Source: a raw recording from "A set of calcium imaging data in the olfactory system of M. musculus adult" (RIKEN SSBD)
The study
In vivo two-photon GCaMP imaging of sensory neuron cell bodies, their axon terminals in glomeruli, and mitral/tufted cells, comparing activity during nasal airflow (natural breathing, artificial sniffing or continuous flow) and during odors at several dilutions.

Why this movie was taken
It is one trial of an odor series, not chosen for what it shows. A living, tracheotomized mouse expresses GCaMP3 (brighter when calcium rises) in mitral/tufted cells; that the strip shows their dendrites in glomeruli is inferred. Odor: octylamine 1:100 (inferred from the label 'Oct100') for 12 s; onset near 55 s is inferred, not recorded, so the end would be near 67 s. Artificial sniffing, one cycle per 0.6 s (inferred). Both panels show the same 171 x 32 µm strip. Top: gray fluorescence, fixed contrast, lightly smoothed. Bottom: dF/F against the 48-53 s mean, 4 µm blur: black no change, red +30%, yellow +80%, white +150% or more, blue -25%, cyan -50%. 270 frames, 0.103 s apart, each the mean of 3 scans, cover 48.0-75.8 s of an 81 s recording. Motion and bleaching are uncorrected and detector offset is not subtracted.

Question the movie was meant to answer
Does mitral/tufted fluorescence change around the odor exposure or with the sniff cycle and, if so, where and when?

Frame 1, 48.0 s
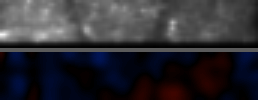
The mitral and tufted cells filmed here are the output neurons of the olfactory bulb, and each normally sends one apical dendrite into a single glomerulus. There its tuft receives glutamate from axons of sensory neurons sharing one odorant receptor, while periglomerular and short-axon cells supply inhibition. Depolarization and spikes let calcium into the tuft, and GCaMP3 reports this with a lag of tenths of a second, so it follows sustained firing better than single spikes. Because the mouse breathes through a tracheal tube, nasal flow is set by the artificial sniff, which may drive sensory neurons even without odor, since other work shows that many are mechanosensitive. The trial asks what octylamine, an amine, adds to or subtracts from that activity.

At present the dendrites appear to be at rest, before the inferred odor onset. Labelled neuropil forms three fields about 50-60 µm wide, separated by dim gaps, probably neighbouring glomeruli edged by poorly labelled juxtaglomerular cells. The few bright spots may be thick dendrites or strongly expressing cells; resting brightness reflects expression as well as calcium. Departures from baseline are weak, patchy and of both signs, slightly positive in the dimmest field, which could be spontaneous activity, sniff phase or noise; one frame cannot separate these.

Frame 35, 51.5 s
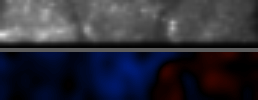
Mitral and tufted cells of the brightest and middle glomeruli are already pulsing about once every 0.6 s, before the inferred odor onset, as if air moving through the nose drives them without odor. The brightest field reaches 16-17% above baseline at 48.7 s and about 12% at 51.1 s, and swings by roughly 10% from trough to peak on average; the middle field swings by about 8%, nearly in step with it. The period matches the inferred sniff. In rats, odorless air passed through the nose likewise gives some mitral/tufted cells a breathing-like rhythm, attributed to mechanosensitive sensory neurons (PMC3027679).

The dimmest field barely joins, with swings of 2% or so. Tissue movement alone should modulate all three fields, so the pulses are probably calcium, and the third glomerulus probably has a receptor or circuit that airflow hardly engages. Underneath its pulses the middle field drifts from 3-4% above baseline around 49-50 s to about 4% below by 51.5 s, which could reflect slowly changing inhibition or drive. Any odor response must exceed these pulses.

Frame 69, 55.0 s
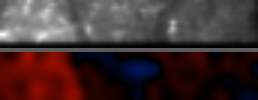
Mitral and tufted tufts of the brightest glomerulus have just passed one unusually large pulse and now sit in the trough after it. Their 0.6 s rhythm has continued, with a 14% peak at 53.5 s, but at 54.7 s they reach about 23%, above any earlier pulse, before sagging to about 13% at 54.9-55.0 s. The pulse fills the visible field and stops at the dim gap beside it, as expected if sensory axons carrying one receptor release glutamate onto tufts that share a glomerulus.

The middle field rises only to about 6% on the same beat and is back near baseline by 55.0 s, and the dimmest field stays flat, which argues against a strip-wide artefact. Earlier the middle field's pulses rode on a slow dip, reaching about 10% below baseline at 52.0 s, and that dip lifted before this beat, so it is not odor-evoked inhibition.

This pulse could be the first sniff carrying a little octylamine, or only a strong airflow-driven one. Three other trials of the same series lack a comparable forerunner, so it cannot yet be credited to odor.

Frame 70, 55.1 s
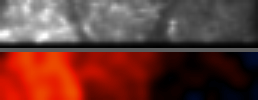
Mitral and tufted cells of the first and middle glomeruli are excited together by a new and much stronger input. Within one 0.1 s step, tufts in the brightest field jump from about 13% to 36% above baseline, and those in the middle field from just below zero to about 15%, the lingering low patch included. Both exceed anything either field did at rest. The middle glomerulus is therefore not lagging: it rises on the same beat as its neighbour, only less. The dimmest field beyond the next gap stays near baseline, which makes a strip-wide focus shift or brightening unlikely.

The rise comes on the beat of the resting rhythm, so an inhalation probably delivers octylamine to both sets of sensory axons at once. The middle glomerulus may respond less because its receptor binds the odor less well or because local inhibition is stronger. Its fine processes brighten too, so light spread from its neighbour is unlikely to explain everything.

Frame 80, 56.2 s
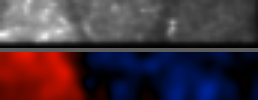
The mitral and tufted tufts of both responding glomeruli have fired a strong calcium burst that is already subsiding. They peak together at 55.3 s, about 70-80% above baseline in the brightest field and about 30% in the middle one, so the two share timing but not strength. Calcium falls until 55.6 s, then rebounds slightly at 55.9 s, one inferred sniff after the peak, as a second inhalation would do if it added a smaller input to a decaying one.

By 56.2 s the brightest field keeps about 20%, while the middle field has slipped just below baseline. Periglomerular inhibition, presynaptic inhibition of sensory axons or spike adaptation could cut the burst short, with GCaMP3 decay smoothing the fall.

The dimmest field has not joined and sits about 5% low. The dip returns with similar size in three other trials of the series, so a chance focus shift is unlikely, and lateral or local inhibition at odor onset is a better guess.

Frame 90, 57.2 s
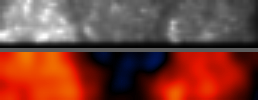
Mitral and tufted cells of the third, dimmest glomerulus have now been recruited, about two seconds after the others. Their calcium climbs from about 5% below baseline to near zero by 56.7 s, then steeply to about 25% above by 57.2 s. The process beside the gap and fine dendrites within the field brighten most. Odor accumulating over several sniffs may finally drive a less sensitive receptor, or excitation may overcome early inhibition. The same field also starts about two seconds late in three other trials, so the delay belongs to this glomerulus's response.

The brightest glomerulus is driven again on each beat: it rises to about 43% at 56.6 s, sags to about 20% by 56.8 s and reaches about 47% at 57.1 s. With the earlier peak and shoulder, this gives four events roughly 0.6 s apart, in step with its resting rhythm, as expected of sniff-locked input, though airflow was not recorded.

The middle glomerulus stays near or slightly below baseline, consistent with adaptation or inhibition; its contrast with both neighbours makes a uniform focus shift unlikely.

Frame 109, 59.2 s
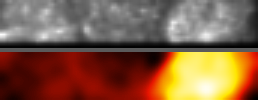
Mitral and tufted cells of the third glomerulus now dominate the response, with a larger and more sustained activation than the first glomerulus's. Their calcium climbs to about 65-70% above baseline by 57.5 s and to about 120% at 58.0 s, then peaks near 130% at 58.5 s and is still about 110% at 59.1-59.2 s. A patch deep within the field, probably a thick or strongly driven dendrite, exceeds 150%. The plateau is pulsed too, with peaks at 58.0, 58.5 and 59.1 s, so each inhalation probably refreshes it.

The first glomerulus misses one beat: it fades to about 4% at 57.9-58.0 s, with no clear pulse near 57.7 s, just as the third climbs fastest. It then fires again on schedule, to about 44% at 58.4 s and 33% at 58.9 s. A weak beat during the third field's climb recurs in some but not all other trials, so brief lateral inhibition is possible. Recovery while the third is near its maximum argues against lasting mutual suppression.

The middle glomerulus is low at 57.3-57.5 s, about 10% below baseline in its core, perhaps by inhibition, and reaches about 10% above by 59.2 s.

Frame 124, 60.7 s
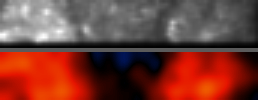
Mitral and tufted cells of the first and third glomeruli both keep pulsing with the inferred sniff, but the first is briefly waxing while the third wanes. The first peaks at about 43% above baseline at 59.6 s, 54% at 60.2 s and 36% at 60.7 s, with troughs of 5%, 20% and 25% between. Averaged over a cycle it roughly doubles, from about 20% to 40%, then eases. The third loses height beat by beat, from about 110% at 59.2 s to peaks of 78% at 59.8 s and 61% at 60.3 s, reaching 28% by 60.7 s. Its peaks come about 0.2 s after the first's, so the two output channels fire at different moments of one sniff. Receptor adaptation or growing inhibition could drain the third.

The middle glomerulus now peaks weakly at 59.3, 59.9 and 60.4 s, between the first's peaks, although at rest the two pulsed together. Octylamine has therefore probably moved its sniff timing by about half a cycle. Changed inhibition could do this, as could a shift between tufted and mitral input, which prefer different sniff phases (PMC7378796). A common tissue movement could not easily reverse one field and spare its neighbour.

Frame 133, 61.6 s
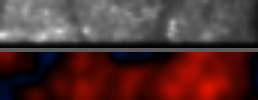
Mitral and tufted cells of the first glomerulus have nearly dropped out of the rhythm, although octylamine should still be present. Their calcium falls from about 36% above baseline to 14% by 61.0 s, makes only a faint shoulder on the beat at 61.2 s, and is near baseline by 61.6 s, with patches slightly below. Sensory adaptation or glomerular inhibition may be weakening the drive.

The third glomerulus also declines, but in pulses: it rebounds to about 39% at 60.8-60.9 s, drops to about 14% by 61.2 s, then recovers to about 22% at 61.4-61.5 s. Brief inputs, probably sniffs, keep refreshing a failing response, each pulse smaller than the last.

The middle glomerulus rises weakly at 61.0 and 61.6 s and dips to baseline between, keeping its new timing half a cycle away from the first's. The falls between pulses are not too fast for the sensor: purified GCaMP3 releases calcium at about 5 per second at 37 °C, a half-time near 0.13 s (PMC4630588). Calcium rhythm is therefore a better reading than tissue motion.

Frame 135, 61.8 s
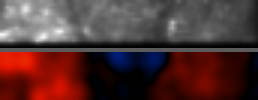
Mitral and tufted cells of the first glomerulus answer another inferred sniff, after an almost silent beat. Their calcium climbs from about baseline at 61.6 s to roughly 12% at 61.7 s and 20% at 61.8 s. Fine dendrites brighten with the surrounding neuropil, unevenly, and one patch exceeds 30%. The rise falls on the same phase of the 0.6 s cycle as the earlier bursts, so it is probably one more beat of an ongoing, weakening drive.

The middle glomerulus does the reverse, falling from about 7% to just below baseline, with one edge 10% below. It keeps the opposite phase it has shown since about 59 s, so the apparent exchange is probably two glomeruli answering the same sniff at different times. Inhibition between them could help set that order, but the movie cannot show it.

The third glomerulus falls from about 16% to 9%, the downstroke of its own late-phase pulse, consistent with its failing response.

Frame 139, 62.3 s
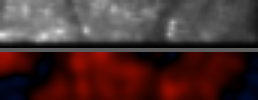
Mitral and tufted cells of the first and middle glomeruli take turns within a single inferred sniff. The first glomerulus holds about 18-20% above baseline until 62.0 s, then falls to about 3% by 62.3 s, with patches below. The middle one sinks to about 6% below at 62.0 s, lowest along its edge nearest the third field, then rises to about 10% above by 62.3 s.

The middle field's peaks at 61.0, 61.6 and now 62.3 s recur near the inferred sniff period, each in the first field's trough. Each half of the exchange fills its own glomerulus and stops at the gap, which fits separate calcium rhythms better than a focus shift of the whole tissue. The small process beside the first gap brightens with the middle field, as one of that glomerulus's own dendrites would. Different input timing or alternating inhibition could produce the order.

The third glomerulus rises only from about 9% to 13% at 62.1 s, then slips back to 7%, a weak remnant of its earlier pulsed response.

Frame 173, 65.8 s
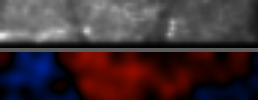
Mitral and tufted cells have largely stopped responding to octylamine, although it should still be present, yet the inferred sniff rhythm persists in two glomeruli. The third settles within several percent of baseline, with ripples of only a few percent. The first averages close to baseline; its beats are weak and irregular, with a low of about 7% below at 64.0 s, a peak of about 11% above at 64.9 s and 5% below at 65.8 s. Receptor adaptation and glomerular inhibition could end the excitation and briefly push firing below rest.

The middle glomerulus shows the clearest rhythm. It peaks about 10% above baseline at 62.8, 63.4, 64.0, 64.6, 65.3 and 65.8 s and drops to zero or slightly below between, averaging only about 3%. It is therefore pulsing rather than held up. Its swing, about 13%, is larger than at rest, and its peaks still fall half a cycle from the first field's. Octylamine seems to have left this glomerulus with almost the same mean activity but a changed timing, a difference that a slow average would miss.

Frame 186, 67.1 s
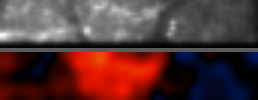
Mitral and tufted cells of the middle glomerulus have abruptly become the most active in the strip, close to the inferred end of octylamine. Their calcium climbs from about 4% above baseline at 66.9 s to 19% at 67.0 s and 28% at 67.1 s, already matching their initial burst. Fine dendrites and neuropil brighten together up to both gaps, whereas the process across the gap beside the third field changes little, so focus shift alone is unlikely.

This rise begins about 12 s after the first odor burst, and the same interval, 11.8-11.9 s, separates the two in three other trials even though their onsets differ by half a second or more. It is therefore probably tied to the odor being switched off. Odor removal may have released these cells from inhibition, the cause proposed for similar after-odor responses in mouse bulb (PMC13066794); a mechanosensory response to switched airflow could also excite them.

Earlier, the first glomerulus pulses to about 16% at 66.2 s and returns near baseline by 66.7 s. The middle one dips about 5% below at 66.2 and 66.7 s, the troughs of its opposite-phase rhythm. The third remains near or slightly below baseline.

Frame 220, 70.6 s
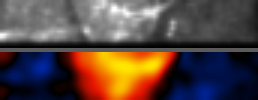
Mitral and tufted cells of the middle glomerulus now sustain a strong response that outlasts the inferred odor end by over three seconds. Their calcium rises from about 30% to 80% above baseline in the core by 67.7 s, more than twice their initial burst, peaks near 85% at 68.3 s, then sinks slowly to peaks of about 70% by 70.6 s, with lower margins. Thick and fine dendrites brighten together while the process across the gap stays steady, so movement cannot explain it. The plateau ripples by about 12% every 0.6 s, at the same phase as before odor ended, so sniff-timed input probably adds to a steady excitation.

The first burst faded within a second, so slow GCaMP3 decay alone is unlikely; firing probably continues. Release from inhibition could start it and recurrent glutamate prolong it. Alternatively, sensory axons silenced by depolarization block may recover as octylamine washes out.

The third glomerulus steps from near baseline to about 7% below between 67.0 and 67.8 s, as the middle one rises, then stays there. Bleaching would not come as a step; lateral inhibition, or loss of weak odor drive, fits better. The first peaks at 16% at 67.9 s, then slips to about 5% below.

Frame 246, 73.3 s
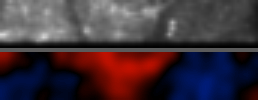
Mitral and tufted cells of the middle glomerulus are now losing their prolonged after-odor response, beat by beat rather than in one smooth decay. Core peaks step down from about 70% above baseline at 70.6 s to 60% at 71.3 s, 54% at 71.9 s, 50% at 72.5 s and 42% at 73.0 s, and the troughs between them from about 47% to 19% by 73.3 s. The thick and fine dendrites that had brightened dim together, and the lower margins reach baseline first. Recurrent excitation, or late sensory input, is probably failing as inhibition and adaptation catch up.

Each rebound comes 0.6 s after the last and at an unchanged phase, as if every inferred sniff refreshes a weakening response. The swings grow slightly while the plateau falls, to nearly 20%, so they are not simply a fixed fraction of brightness, as an intensity or focus flicker would be. They end at the glomerulus's borders.

The third glomerulus stays about 7-8% low even as its neighbour quiets. Its lack of recovery weakens lateral inhibition from that neighbour and leaves slow after-odor suppression, or loss of earlier drive, as better guesses.

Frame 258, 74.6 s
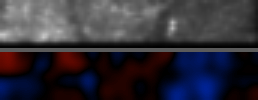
The middle glomerulus's mitral and tufted cells are ending their after-odor response, with an inferred sniff-timed ripple on the decline. Their core calcium rises from about 19% above baseline at 73.3 s to 37% at 73.6 s, drops to about 8% at 74.0 s, recovers to 23% at 74.2 s and is near baseline by 74.6 s. Peaks and troughs both fall, so the steady excitation is probably failing while each inhalation still adds a pulse.

The troughs lie about 0.6 s apart and keep the phase this glomerulus adopted during odor. Drops of this size within 0.3 s are compatible with the sensor, whose calcium release has a half-time near 0.13 s at body temperature (PMC4630588), and the tissue shifts sideways by far less than a dendrite's width. Calcium, rather than movement, therefore probably makes most of the ripple. At 74.6 s, in the middle field's trough, the first glomerulus is near its own small peak, though parts of it remain below baseline.

The third glomerulus stays about 7% low.

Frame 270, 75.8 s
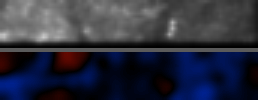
The middle glomerulus's mitral and tufted cells have given up most of their after-odor response and are left with a small rhythm. Their core calcium rises from near baseline at 74.6 s to about 17% above at 74.9 s, is near baseline at 75.2 s, returns to about 14% at 75.4 s, then slips to or just below baseline by 75.8 s.

The remaining swing resembles this glomerulus's resting one in period and is somewhat larger, but it still peaks half a cycle later than before odor. What octylamine changed here has therefore outlasted both the odor and most of the slow response, perhaps through lingering odor or slow inhibition. The rhythm stops at the borders of the field, and neither neighbour shows more than a trace of it. Tissue movement or tracheal breathing would not be expected to respect those borders, so airflow acting on sensory axons remains the better guess, though airflow was not recorded.

The third glomerulus stays about 7% low and much of the first about 5% low, without recovery.

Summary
Mitral and tufted cells relay odor signals that their apical tufts receive from sensory axons within a glomerulus, where local interneurons add inhibition; GCaMP3 reports their calcium here, slower than spikes. In three dendritic fields, probably neighbouring glomeruli, the first (brightest) and middle pulsed together every 0.6 s before odor, by about 8-13%, while the third hardly did. The first burst to 70-80% above baseline at 55.3 s, after a small forerunner at 54.7 s, and kept pulsing to 30-55% on most beats until about 60.7 s. The middle one burst alongside it to about 30%, then returned to baseline or below. The third joined around 57 s, reached about 130% at 58.5 s and faded in 0.6 s steps by about 62 s. From about 59 s the middle field's pulses moved half a cycle and stayed there. From 67.0 s it climbed to 80-90% in its core, near the inferred odor end, and declined in steps to baseline by 75.8 s. The third stepped about 7% low as that began and stayed low. Adaptation, inhibition and recurrent excitation could shape these differences, but none was measured.

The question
Yes, to both parts. Fluorescence changes around the inferred odor period, differently in each field: first and middle at 55.0-55.3 s, third from about 57 s, and middle again from 67.0 s. Three other trials of the series show the same sequence, with 11.8-12.0 s between the first burst and the late one in all four, so octylamine is very probably the cause; no blank was examined. Fluorescence also follows the inferred 0.6 s sniff cycle: in the first and middle fields before odor, in the third during its response, and in the middle to the end. Relative to the first field, the third peaks about 0.2 s later, and the middle shifts from in step to half a cycle away. Each rhythm stops at glomerular borders and measured sideways movement is tiny, so motion is an unlikely cause, although airflow and depth movement were not recorded. The late low in the third field is a step, which speaks against bleaching.

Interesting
1. The middle glomerulus responds more strongly and longer near odor end than at onset, in all four trials. This could be release from inhibition, as proposed for after-odor responses in mouse bulb (PMC13066794), recovery of sensory axons from depolarization block, or an airflow-switch response. I am confident of the rise and its timing, not its cause. Varied odor durations, dilutions and blanks, plus sensory-axon imaging, would separate these.

2. Odor reverses the sniff phase of the middle glomerulus while hardly changing its mean activity from about 62 to 66.8 s, and the new phase outlasts the odor by over eight seconds. I am confident of the shift, less of why; altered inhibition or a changed balance of tufted and mitral cells, which prefer different phases (PMC7378796), are guesses. Recording airflow, imaging axons and tufts together and separating the two cell types would test it.

3. The third glomerulus starts about two seconds after the first, with the same delay in each trial, but reaches a larger fractional response. Low receptor affinity with slow odor build-up, or early inhibition, could delay it; a small dip precedes its rise in every trial. The delay is secure; the size ranking is less so, because baselines differ and detector offset remains. Measuring odor concentration, testing dilutions and blocking GABA receptors locally would help.

